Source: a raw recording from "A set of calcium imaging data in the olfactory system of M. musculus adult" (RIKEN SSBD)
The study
In vivo two-photon GCaMP imaging of the adult mouse olfactory system, from sensory neurons to mitral/tufted cells. The collection compares activity during nasal airflow (natural breathing, artificial sniffing or continuous flow) and during odors at several dilutions.

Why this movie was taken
It is one trial of many, with amyl acetate at 1:2000 (odor and dilution inferred from the file label). A companion trial in the series uses increased nasal airflow. The strip shows olfactory bulb glomeruli, with signal inferred to be from mitral/tufted cell dendrites; GCaMP variant not recorded. Artificial sniffing, one cycle per 0.6 s (inferred). Both panels show the same 445 x 24 µm strip. Top: gray fluorescence, lightly smoothed. Bottom: dF/F against the mean of 36-41 s, 4 µm blur, detector offset not subtracted: black no change, red +30%, yellow +80%, white +150% or more, blue -25%, cyan -50%. Frames are 0.107 s apart, each the mean of 3 scans, covering 36.0 to 63.9 s of a 70 s recording. Stimulus times are not recorded; onset at about 43 s is inferred from other sampled trials; the end is unknown. No motion or bleaching correction, so shifts or drift can look like signal. It may be uneventful.

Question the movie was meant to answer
Does glomerular calcium signal change around the odor period, and if so where, in which direction and with what timing relative to the sniff cycle?

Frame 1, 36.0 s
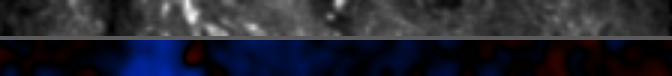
Mitral and tufted cells each send an apical dendrite into a glomerulus, a ball of neuropil where the axons of sensory neurons expressing one odorant receptor converge and release glutamate. Periglomerular and short-axon cells there inhibit both the axon terminals and the dendrites. GCaMP, here probably in the mitral/tufted dendrites, brightens as calcium enters during synaptic drive and spiking. In other work, airflow alone can drive these circuits, since many sensory neurons also respond to mechanical force, so glomeruli often follow the sniff cycle before any odor arrives [PMC7378796]. The trial asks how amyl acetate alters that rhythm: by adding excitation, suppressing it, or shifting its phase.

The tissue is still in its pre-odor state, with artificial sniffing presumably running. Dim, even neuropil surrounds a few bright, elongated profiles, probably thick dendrites or tufted cell bodies, and the dark gaps may be vessels. One patch of neuropil next to the brightest profiles sits about 12% below its own baseline mean (detector offset is still included, so true fractional changes are probably larger), and the neuropil on the profiles' other side is about 5% low, while the rest stays near baseline. That patch may be a glomerulus between sniff-driven calcium peaks, which would mean it is already active without odor. One frame cannot separate this from slow drift or a tissue shift; recurrence every 0.6 s would support it.

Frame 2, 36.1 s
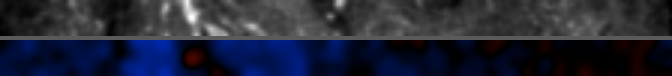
Calcium is probably still falling between sniff-driven peaks, and the low now takes in more of the neuropil. The patch beside the bright profiles stays about 12% below its mean, while the neuropil on their other side has dropped to about 9% below and the end tissue beyond the patch to about 5% below. The far end of the strip stays near baseline, so the fall is not uniform.

If this is real, neighbouring glomeruli share a trough: sensory input pauses between inhalations, the dendrites receive less glutamate, and pumps and exchangers clear their calcium. Local inhibition could deepen it. The bright profiles barely change, and the small raised spot beside them persists, which fits a slight tissue displacement at a sharp edge better than local firing. A small focus shift could also dim a broad stretch, so a rebound within the next few tenths of a second is the test.

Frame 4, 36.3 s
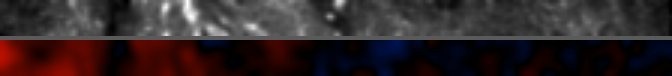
The glomerular dendrites are refilling with calcium, as expected if a new inhalation has restarted sensory input. The end tissue and the patch between the dark gap and the bright profiles turn upward together, both crossing their means within about 0.1 s. The end now averages about 11% above its mean, and about 20% in its most active part, while the patch has swung from 12% below to 8% above. Tissue on the far side of the profiles is still low when these two have recovered and only then rises slightly above baseline. The most distant stretch stays nearly flat.

This rebound supports the sniff-trough reading, though one swing does not establish a rhythm. The delay on the far side suggests that glomeruli have different phases, probably because their receptor inputs differ in airflow sensitivity or latency, or because local inhibition delays some of them. The bright profiles hold their positions, which argues against a large sideways shift; a tilt in focus remains possible.

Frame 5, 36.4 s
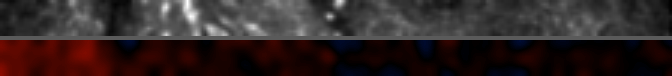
The glomerular neuropil at the near end of the strip is holding its calcium while its neighbour is already giving some back. Beyond the dark gap, the end tissue stays about 10% above its mean and has become more even. Between the gap and the bright profiles, the signal slips from about 8% to 4% above baseline. The dendrites there probably receive a briefer burst of sensory input, or local inhibition cuts it short; the end glomerulus may have longer-lasting drive or slower clearance. GCaMP's own decay blurs that timing, so a drop within 0.1 s may also include noise or slight movement.

On the far side of the profiles, the neuropil stays slightly raised, and the small dip farther along largely fades into patchy flicker around baseline, so I read no event there. The activity remains local, and a second cycle is still needed to tie it to the sniff.

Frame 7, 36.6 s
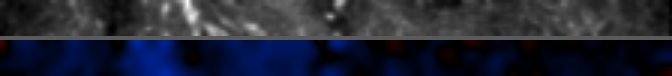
The glomerular dendrites are losing calcium again, and a second trough arrives about 0.5-0.6 s after the first, close to the inferred sniff period. This strengthens the case for airflow-coupled activity before odor, although two troughs are still few and a pump-locked tissue movement would repeat at the same interval.

The patch between the dark gap and the bright profiles dips first, about 4% below its mean while the end glomerulus is still 4% above. Within another 0.1 s the end tissue also falls to about 4% below, the neuropil on the profiles' far side to about 7% below, and the patch to about 11% below. The end glomerulus therefore rose with the patch but empties about 0.1 s later, probably through longer sensory drive. Beyond the second dark gap the tissue is only faintly low, so its input is probably weak.

Pumps and exchangers are probably clearing calcium as glutamate release pauses, perhaps helped by inhibition.

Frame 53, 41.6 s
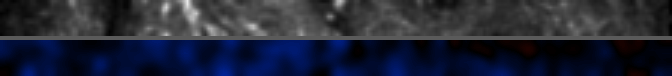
The glomeruli are still in the same airflow-driven rhythm about 5 s later, with no sign yet of an odor response. The cycle lasts 0.60 s and its size has not changed: the patch beside the bright profiles swings between about 10% below and 11% above its mean, and the end tissue over a slightly smaller range. The current frame falls just after the patch's trough, when it has begun to refill.

The order also recurs. The end tissue and the patch rise together, the profiles' far side follows about 0.1 s later and more weakly, and the patch empties while the end tissue stays high. Over the repeated cycles the end lags the patch by about 40 ms, the far side by about 65 ms and the tissue beyond the second gap by about 140 ms, with ever smaller swings. More prolonged sensory drive or weaker inhibition could explain the end's longer hold; receptor latency could explain the later groups.

Sideways movement locked to the sniff is less than 0.1 µm, so this stagger is probably calcium, though pump-locked focus changes remain possible. The distant stretch stays nearly flat, so it probably receives little airflow-driven input.

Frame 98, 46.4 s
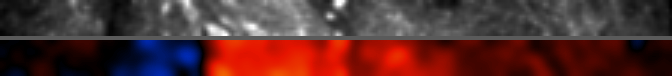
The odor has probably arrived, and it excites two groups of glomerular dendrites one after the other. Those beyond the second dark gap respond first: from about 43.4 s their calcium climbs to 45% above its mean within 0.4 s and peaks near 55% at 44.2 s, higher at the core, while the distant stretch rises to about 17%. The far side of the bright profiles shows only an enlarged sniff peak at 43.6 s, falls back, and takes its main step with the next inhalation at about 44.0 s, reaching 50% by 45.4 s. Amyl acetate probably binds both groups' receptors, with higher sensitivity or faster access in the first.

The ranking has since reversed: the far side still swings between about 33% and 46%, while the first group has sunk to 21-35%, probably through faster adaptation. The 0.6 s rhythm survives on top. The near-end tissue is mildly excited, its trough raised to baseline and its peak to about 17%. The patch before the profiles peaks at only 0-5% and averages about 4% below its mean, through lateral inhibition or reduced sensory glutamate, which accompanies most mitral/tufted suppression elsewhere [PMC8059884].

One profile beside that patch is low, but it sank before the odor rise, so it is probably not part of the response. The sharp, opposite-signed border between patch and excited neuropil argues against a general focus shift.

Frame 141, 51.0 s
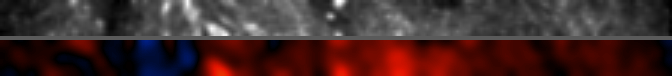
The odor-driven calcium load is receding while the airflow rhythm continues. On the far side of the bright profiles, the sniff-averaged signal has slid from about 36% to 15% above baseline without a break, and now swings between about 10% and 21%. This smooth decline, already under way in the group that responded first, fits adapting sensory neurons or growing inhibition of their terminals better than a sudden end of the odor, though the stimulus times are not recorded. In other work, habituation of glomerular responses to a long odor reflects reduced peripheral input [PMC4585128].

The timing has also changed. The far side now cycles almost in step with the patch before the profiles, about 10 ms behind it rather than the 65 ms seen before odor. The odor has therefore advanced its phase, perhaps because receptor-driven current reaches threshold earlier in the inhalation. The tissue beyond the second gap peaks about 22% above its mean, now equal to its neighbour, and follows it by about 65 ms, suggesting slower input or longer-lasting drive. The near-end tissue dips below baseline again, and the patch peaks about 9% above it, consistent with weakening suppression.

The low profile beside that patch stays low throughout the cycle, while a raised one across the border remains about 25% up, outlasting much of the neuropil around it.

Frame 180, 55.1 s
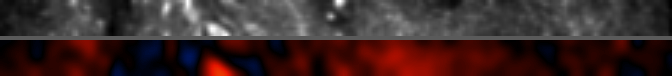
The excited glomeruli are near their pre-odor calcium level but not yet back to their pre-odor rhythm, and the group beyond the second dark gap still carries residual excitation. On the far side of the bright profiles, the dendrites now swing from about 2% below to 11% above their mean, so pumps and exchangers have cleared most of the odor load. Their cycle nevertheless stays in step with the patch before the profiles instead of trailing it by about 65 ms, so odor input probably still shapes its timing. The near-end tissue swings from about 5% below to 14% above. The patch swings from about 10% below to 9% above and empties first, so its earlier suppression has lifted.

Beyond the second gap, the dendrites never reach baseline: they swing from about 5% to 17% above it, about 80 ms after the far side. Continuing odor or slowly adapting receptor input could sustain this; slow drift is less likely because the tissue has moved sideways by well under half a micrometre.

The low and high profiles both still follow the cycle, by roughly 10 points. The raised one, about 15-25% up, may be a dendrite of the excited glomerulus with a longer-lasting response; the low one probably reflects a slight shift at a sharp edge.

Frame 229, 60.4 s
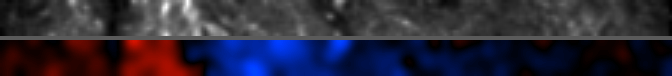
The glomeruli that amyl acetate excited have lost their drive and fallen below their pre-odor level, in two steps. From about 55.3 s the group beyond the second dark gap drops from about 10% above its mean to slightly below within half a second, and its airflow rhythm nearly disappears as it settles about 6% low. This abrupt loss fits the odor ending. The far side of the bright profiles holds near baseline for another second, then falls from about 56.4 s to 14% below by 57.5 s and about 19% below by 59-60 s, with its swing cut from about 12 points to 3-4. Adapted sensory neurons or lingering presynaptic inhibition could be cutting the airflow-driven glutamate release, with local inhibition adding to it.

The neighbouring circuits still follow the airflow. The patch before the profiles rebounds at about 55.5 s, just as the first group collapses: its peaks jump from about 9% to 18-24% above its mean, easing to about 17% now, perhaps through relief from inhibition. The near-end tissue keeps its swing and refills slightly later.

The tissue holds its sideways position through both falls. A fine profile beyond the second gap stands out only because the glow around it fades, while its own brightness hardly changes. A change in focal depth cannot be excluded, but the staggered, oppositely directed changes favour activity.

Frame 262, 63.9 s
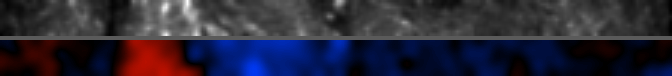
The glomerular dendrites that amyl acetate excited are still depressed, so the far side of the bright profiles has now been low for about 7 s. It stays roughly 13-20% below its mean, slightly shallower than before, and a small rhythm is returning: a swing of about 5 points that again trails the patch by about 60 ms, as before odor. Beyond the second dark gap the neuropil remains about 6% low with barely any rhythm. Weakened glutamate release from adapted or presynaptically inhibited sensory axons could cause this. Uniform bleaching could not, because the patch is raised, though a change in focal depth is not excluded.

Airflow still drives the patch before the profiles, from about 5-11% below to 17-19% above its mean. Its swing resembles the pre-odor one, shifted upward by about 5%, so I would replace the idea of a stronger sniff response with a raised calcium level, or a focus offset. Both near glomeruli trough together, and the end tissue again lags slightly. The end now peaks at only 0-5%, but mainly because its whole level has sunk by about 5%; its swing is close to the early one, so its airflow drive has weakened little. Recovery after the odor therefore differs between glomeruli.

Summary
In each glomerulus, sensory axons release glutamate onto mitral/tufted dendrites. Calcium enters, pumps clear it, and local interneurons shape the balance. From 36 to about 43 s, near glomeruli already cycled every 0.60 s, probably driven by airflow: the patch before the bright profiles swung about 10% either side of its mean, and other groups followed with smaller swings and longer lags. At 43.4 s dendrites beyond the second dark gap rose abruptly, peaking near 55% at 44.2 s, probably as amyl acetate arrived. The far side of the profiles took its main step one sniff later, at 44.0 s, and peaked near 50% at 45.4 s. Both declined smoothly, probably by adaptation, while the patch was mildly reduced. At 55.3-55.8 s the first group collapsed and the patch rebounded; at 56.4 s the far side began to fall, to 14-20% below its mean, and stayed low. The increased-airflow trial also drops at 55.3-55.7 s, so the stimulus probably ended then. Its strongly excited near end also falls below its mean, so I favour a post-stimulus loss of drive over a tissue shift; focal depth cannot be checked directly.

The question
Largely answered for this trial. Signal rises first beyond the second gap (43.4 s), then on the far side of the profiles (44.0 s), and weakly at the near end and in the distant stretch; the patch dips by about 4%. The sniff rhythm continues on top. Its relative timing changes: the far side trailed the patch by 65 ms before odor, by about 35 ms at 44.5-47 s and by less than 10 ms from 47.5 to 55 s, then by 60-70 ms again afterwards. Averaging cycles resolves these differences below one frame. In the airflow trial the same lag stayed at 59-66 ms during the stimulus, so the shift goes with the odor, not with stronger flow. Phase relative to inhalation itself cannot be given without a sniff record. Stimulus times are inferred, and there is one trial of each kind.

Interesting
1. Amyl acetate advances the sniff phase of an excited glomerulus by about 60 ms relative to its neighbour, while increased airflow does not. Phase outlasts most of the amplitude response: at 51-55 s the far side was near baseline but still advanced. Receptor current reaching threshold sooner could explain it. Moderate confidence; one trial. Test with a recorded sniff, several dilutions and repeats.

2. Odor excitation differs in latency and adaptation: the group beyond the second gap leads and starts to fade sooner, yet keeps a residual 5-17% at 55.1 s when the far side is near baseline. Receptor affinity, odor access and adaptation could all contribute. Moderate confidence. Image axon terminals and dendrites together during timed odor pulses.

3. After the stimulus the depression mirrors the earlier excitation along the strip in both trials, and the odor-suppressed patch rebounds. Sideways shifts are far too small to cause it. Adapted input is plausible, as glutamate imaging elsewhere finds mitral/tufted suppression usually accompanied by reduced glutamate [PMC8059884]; presynaptic inhibition is another option. Moderate confidence that it is neural, low in the mechanism. Test with volume imaging, no-stimulus trials, a glutamate sensor and local GABA-B block.

